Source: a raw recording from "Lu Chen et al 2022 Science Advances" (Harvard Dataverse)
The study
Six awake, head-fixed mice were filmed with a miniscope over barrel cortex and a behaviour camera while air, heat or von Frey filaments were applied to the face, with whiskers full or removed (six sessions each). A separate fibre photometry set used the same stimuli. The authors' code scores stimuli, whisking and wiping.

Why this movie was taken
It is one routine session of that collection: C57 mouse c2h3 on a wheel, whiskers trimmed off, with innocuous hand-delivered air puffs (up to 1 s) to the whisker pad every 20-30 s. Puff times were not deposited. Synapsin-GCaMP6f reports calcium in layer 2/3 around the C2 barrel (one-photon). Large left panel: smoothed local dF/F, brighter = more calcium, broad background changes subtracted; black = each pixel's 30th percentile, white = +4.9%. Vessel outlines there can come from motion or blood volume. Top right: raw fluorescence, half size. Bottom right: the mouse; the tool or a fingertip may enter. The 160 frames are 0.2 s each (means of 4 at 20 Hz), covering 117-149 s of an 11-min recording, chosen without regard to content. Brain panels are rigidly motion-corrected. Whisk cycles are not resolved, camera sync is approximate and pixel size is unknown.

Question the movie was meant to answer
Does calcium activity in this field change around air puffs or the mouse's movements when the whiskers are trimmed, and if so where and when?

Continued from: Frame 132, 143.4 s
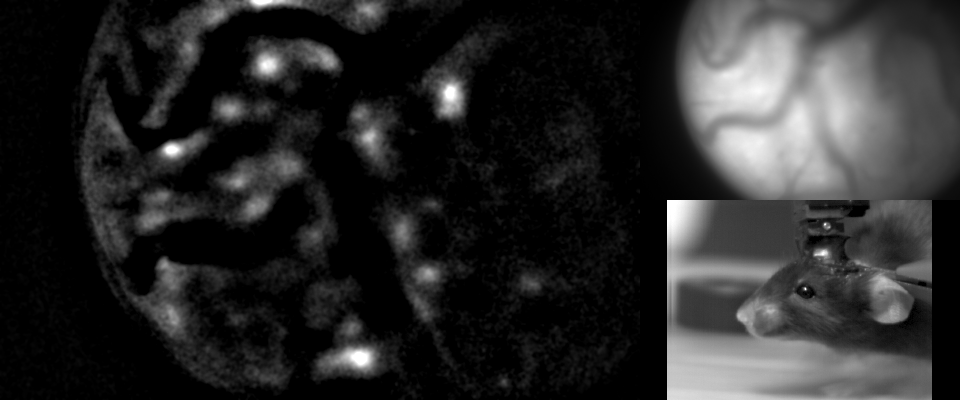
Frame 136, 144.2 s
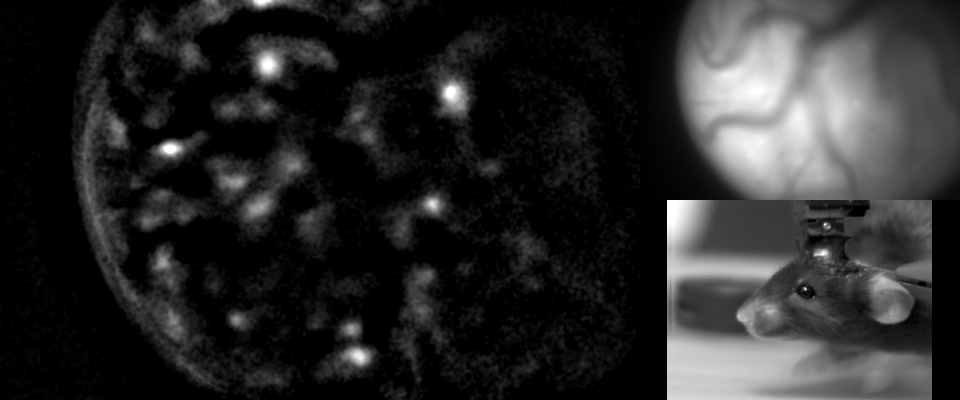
Broad layer 2/3 fluorescence rises to a high plateau while the mouse walks, even as the glow around the vessels drains. Raw fluorescence peaks near 143.8-144.0 s, about 10% above its level before the tool came, while the dark vessel outlines break up. The draining glow is therefore mostly the end of the vascular contrast, not a loss of shared calcium; part of the gain is less absorption, but a broad increase with walking is likely. In other mice, running raises activity in most layer 2/3 neurons of barrel cortex without touch (PMC6565743).

The lone cell beyond the large vessel, active during the earlier walking and nearly silent while the mouse was still, climbs steadily from barely visible to bright. Another cell emerges inside the wedge from about 143.6 s. The small neighbour of the bright deep-wedge cell strengthens until about 144.0 s, then levels off, while that bright cell narrows as its calcium begins to clear. Such separate courses favour independent spiking in individual neurons, although the fading glow also sharpens them. The streak along the lower branch is more likely vascular or motion-related.

The mouse keeps walking, eye open and no tool nearby, so locomotion, with whisking and arousal, is the likeliest support for both the plateau and the lone cell.

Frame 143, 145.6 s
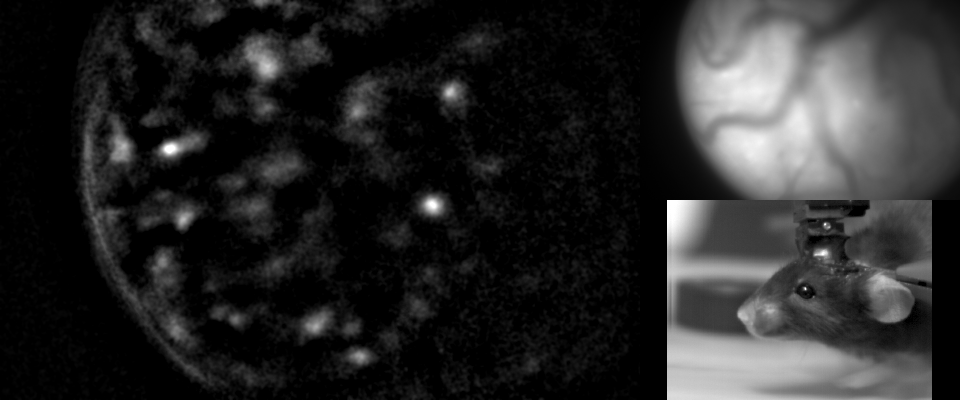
Layer 2/3 keeps turning over as the mouse walks, with some neurons clearing calcium while others are recruited. The bright cell beyond the large vessel and the one deep in the wedge both dim over about a second, and the deep cell's small neighbour fades with them, so their spiking has probably slowed or stopped. The lone cell on the far bank instead keeps climbing through 145.6 s, which suggests continued spiking.

New activity arises in the wedge: one small site appears at 144.4 s and is nearly gone by 145.4 s, as a brief burst would be, while another emerges by 145.2 s and keeps strengthening. A site beside the side branch also condenses from 144.6 s. These sites appear at least 3 s after the tool came, too late for direct trigeminal drive.

The mouse walks continuously, so movement or arousal input is the likelier drive. The lower-branch streak vanishes by 145.4 s while cells nearby follow separate courses, supporting its vascular or motion reading.

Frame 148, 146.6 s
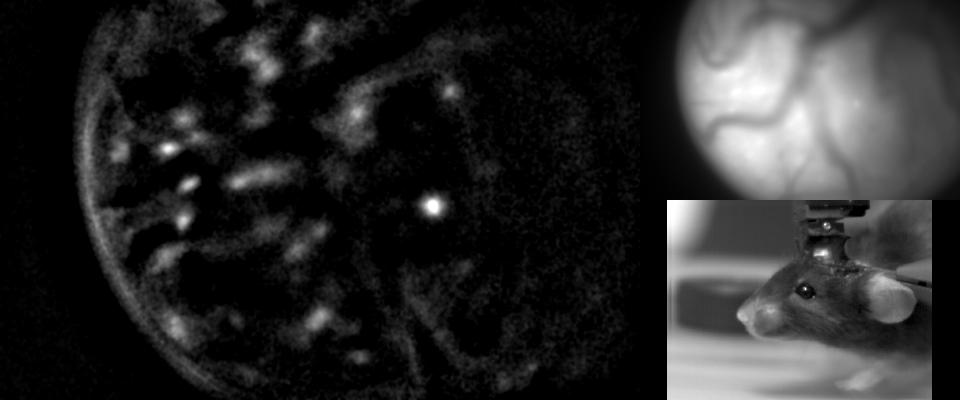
Layer 2/3 starts another small round of recruitment during continued walking, with no facial stimulus. A new compact cell emerges between the upper arc and the side branch at 146.0 s and brightens through 146.6 s, and another site appears closer to the arc from 146.4 s. A nearby diffuse patch sharpens into a streak with one brighter end. That end may be a neuron, but the elongated shape also fits neuropil or a vessel edge. The wedge site that appeared at 145.2 s keeps climbing.

Meanwhile, the upper cell beyond the large vessel and the patch near the window's edge dim as their calcium clears. The lone cell on the far bank stays at or near the display ceiling, so its spiking probably continues.

The mouse's forepaw keeps cycling beneath its chest, eye open and no tool nearby, and raw fluorescence rises by about 4% across the field from 146.0 s. The vessels as a whole brighten against the tissue over the same period, although bright banks flank the lower branch and the rim strengthens. This is the opposite of the darkening after each facial stimulus, so steady walking alone does not reproduce that vascular response.

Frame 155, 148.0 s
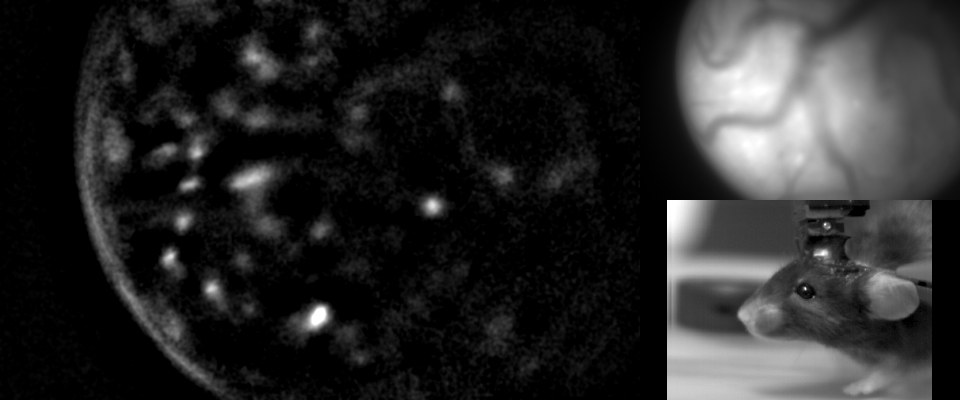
Layer 2/3 keeps turning over during walking, and the wedge neuron between the side and lower branches that had been climbing since about 145.2 s is now strongly active. Its rise steepens after 146.8 s, it reaches the display ceiling by 147.6 s and holds there, while a matching bright spot emerges in raw fluorescence. A build-up lasting more than 2 s suggests repeated spiking that loads calcium faster than it clears, rather than one burst. A smaller site nearer the window's edge appears at 147.6 s and strengthens. The lone far-bank cell dims instead, so its spiking has probably slowed, and the site near the branch point fades.

The streak near the side branch contracts toward its brighter end, which intensifies while the surrounding glow recedes. That favours a neuron within it, though overlapping cells or neuropil could explain the elongation.

The mouse's forepaw keeps changing position, eye open and no tool nearby, yet the vessels brighten until about 147.0 s and then darken again by 148.0 s. Steady stepping does not by itself set the vessel pattern.

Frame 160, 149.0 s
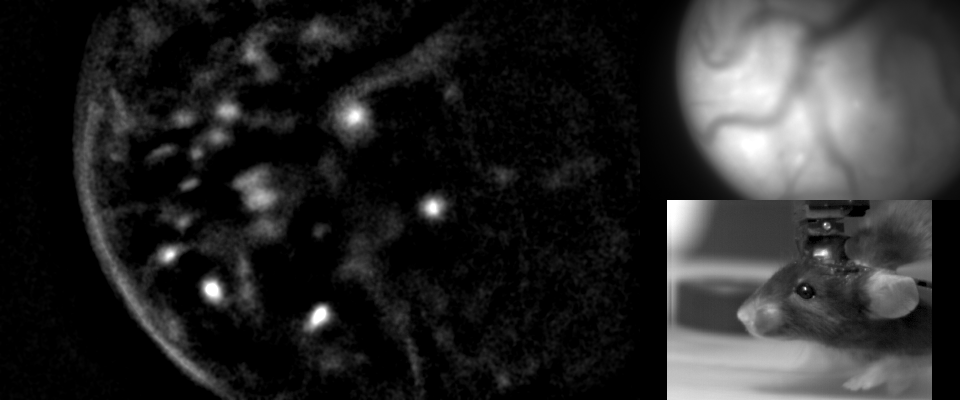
Layer 2/3 reactivates a site beside the large vessel as walking continues. On the far bank of the trunk, near the branch point, the patch that had just faded strengthens again from 148.2-148.4 s and becomes a bright core with a soft halo by 149.0 s. Repeated spiking in a slightly out-of-focus cell, with neuropil around it, could produce this. The smaller site nearer the window's edge climbs to the display ceiling, and the lone far-bank cell brightens again after 148.6 s, while the strongly recruited wedge neuron shrinks slightly as its calcium begins to clear.

The streak near the side branch dims as a separate patch condenses beside it, so my single-neuron reading was too simple; overlapping cells or neuropil fit better.

The mouse's forepaw repeatedly appears and disappears as it walks, eye open and no tool nearby, so movement or arousal probably contributes. Yet the cells rise and fall separately, which suggests selective recruitment rather than one shared command. Bands beside the trunk and lower branch strengthen too; those following vessels may reflect motion or blood volume.

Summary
Facial afferents can drive barrel cortex through brainstem and thalamus, while movement and arousal inputs also reach layer 2/3. GCaMP6f reports the resulting spikes as calcium that outlasts them. Over this movie, activity broadly followed the mouse's behaviour, and small sets of neurons took turns within it.

The mouse walked from 117.0 s to about 123 s with one short pause, stood still until 141.2 s, then walked to the end. The tool came over the snout at about 121.2 and 141.0 s. The mouse shut its eye and turned its ear at 121.4 and 141.4 s, a defensive reaction that does not need whisker shafts. The vessels then darkened and widened, peaking near 123.0 and 142.8 s. Selected neurons climbed to the display ceiling near 123.0 and 143.4-143.8 s.

During stillness activity thinned, quietest near 132 s, then grew denser from 137 s before the tool returned. After the second stimulus raw fluorescence rose about 10% as the mouse walked, and different neurons became strongly active in turn up to 149.0 s.

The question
Partly. Activity changed around both facial stimuli, but movement changed too. Raw fluorescence rose broadly near each lid closure: by 3-5% beyond the large vessel at 121.4-121.6 s, and by about 4% over much of the field at 141.4-141.9 s. A neuron at the wedge's apex appeared from 141.2 s. Strong single cells followed in the wedge (123.0-124.2 s) and, the second time, deep in the wedge, beyond the vessel and under the upper arc (143.4-144.2 s). The diffuse glow on the vessel banks at 122.0-123.4 and 142.0-143.0 s is mainly a vascular effect: vessels darkened and widened while raw fluorescence dipped.

The clearer relation is with walking. The lone cell beyond the vessel was bright in both walking periods and nearly silent in stillness, and sites switched on within a few tenths of a second of walking resuming at 118.2 s. Activity also rose without walking (137.3-139.3 s). The movie cannot assign any response to the air puff: there are two stimuli, the first came during walking and was followed by a stop, the second was followed by walking, puff times are missing and whisking is unresolved. One whiskered session from this mouse showed similar broad rises and vessel darkening, but without puff times or matched walking it cannot show what trimming changed.

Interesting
1. One cell may follow locomotion. The lone cell beyond the large vessel peaks at 119.0 s, is almost silent from 125 to 141 s and returns from 143.2 s, tracking limb movement over these 32 s. It starts about 2 s after walking does the second time, so arousal could matter more than stepping. Same location: fairly sure; tuning: low to moderate, from two walking periods. Test by extracting cells across the session and regressing them on wheel speed, pupil and puff times.

2. A facial stimulus with its flinch is followed by apparent vessel dilation within about 1-1.5 s. Vessels become darker and wider together while tissue fluorescence dips, which a focus change or brain shift explains poorly. Comparable darkening follows face movements in four other sessions, in four mice counting this one. Fairly sure it is vascular; whether puff, startle or movement drives it is open. Test with a calcium-independent reference channel and sham approaches without air.

3. Strong single-cell signals reach the ceiling about 1.6-2.4 s after both lid closures, once as walking stopped and once as it began. The shared timing may reflect arousal or recurrent firing more than locomotion. Low confidence, from two events. Test with two-photon imaging and timed puffs, delivered separately in still and walking mice.

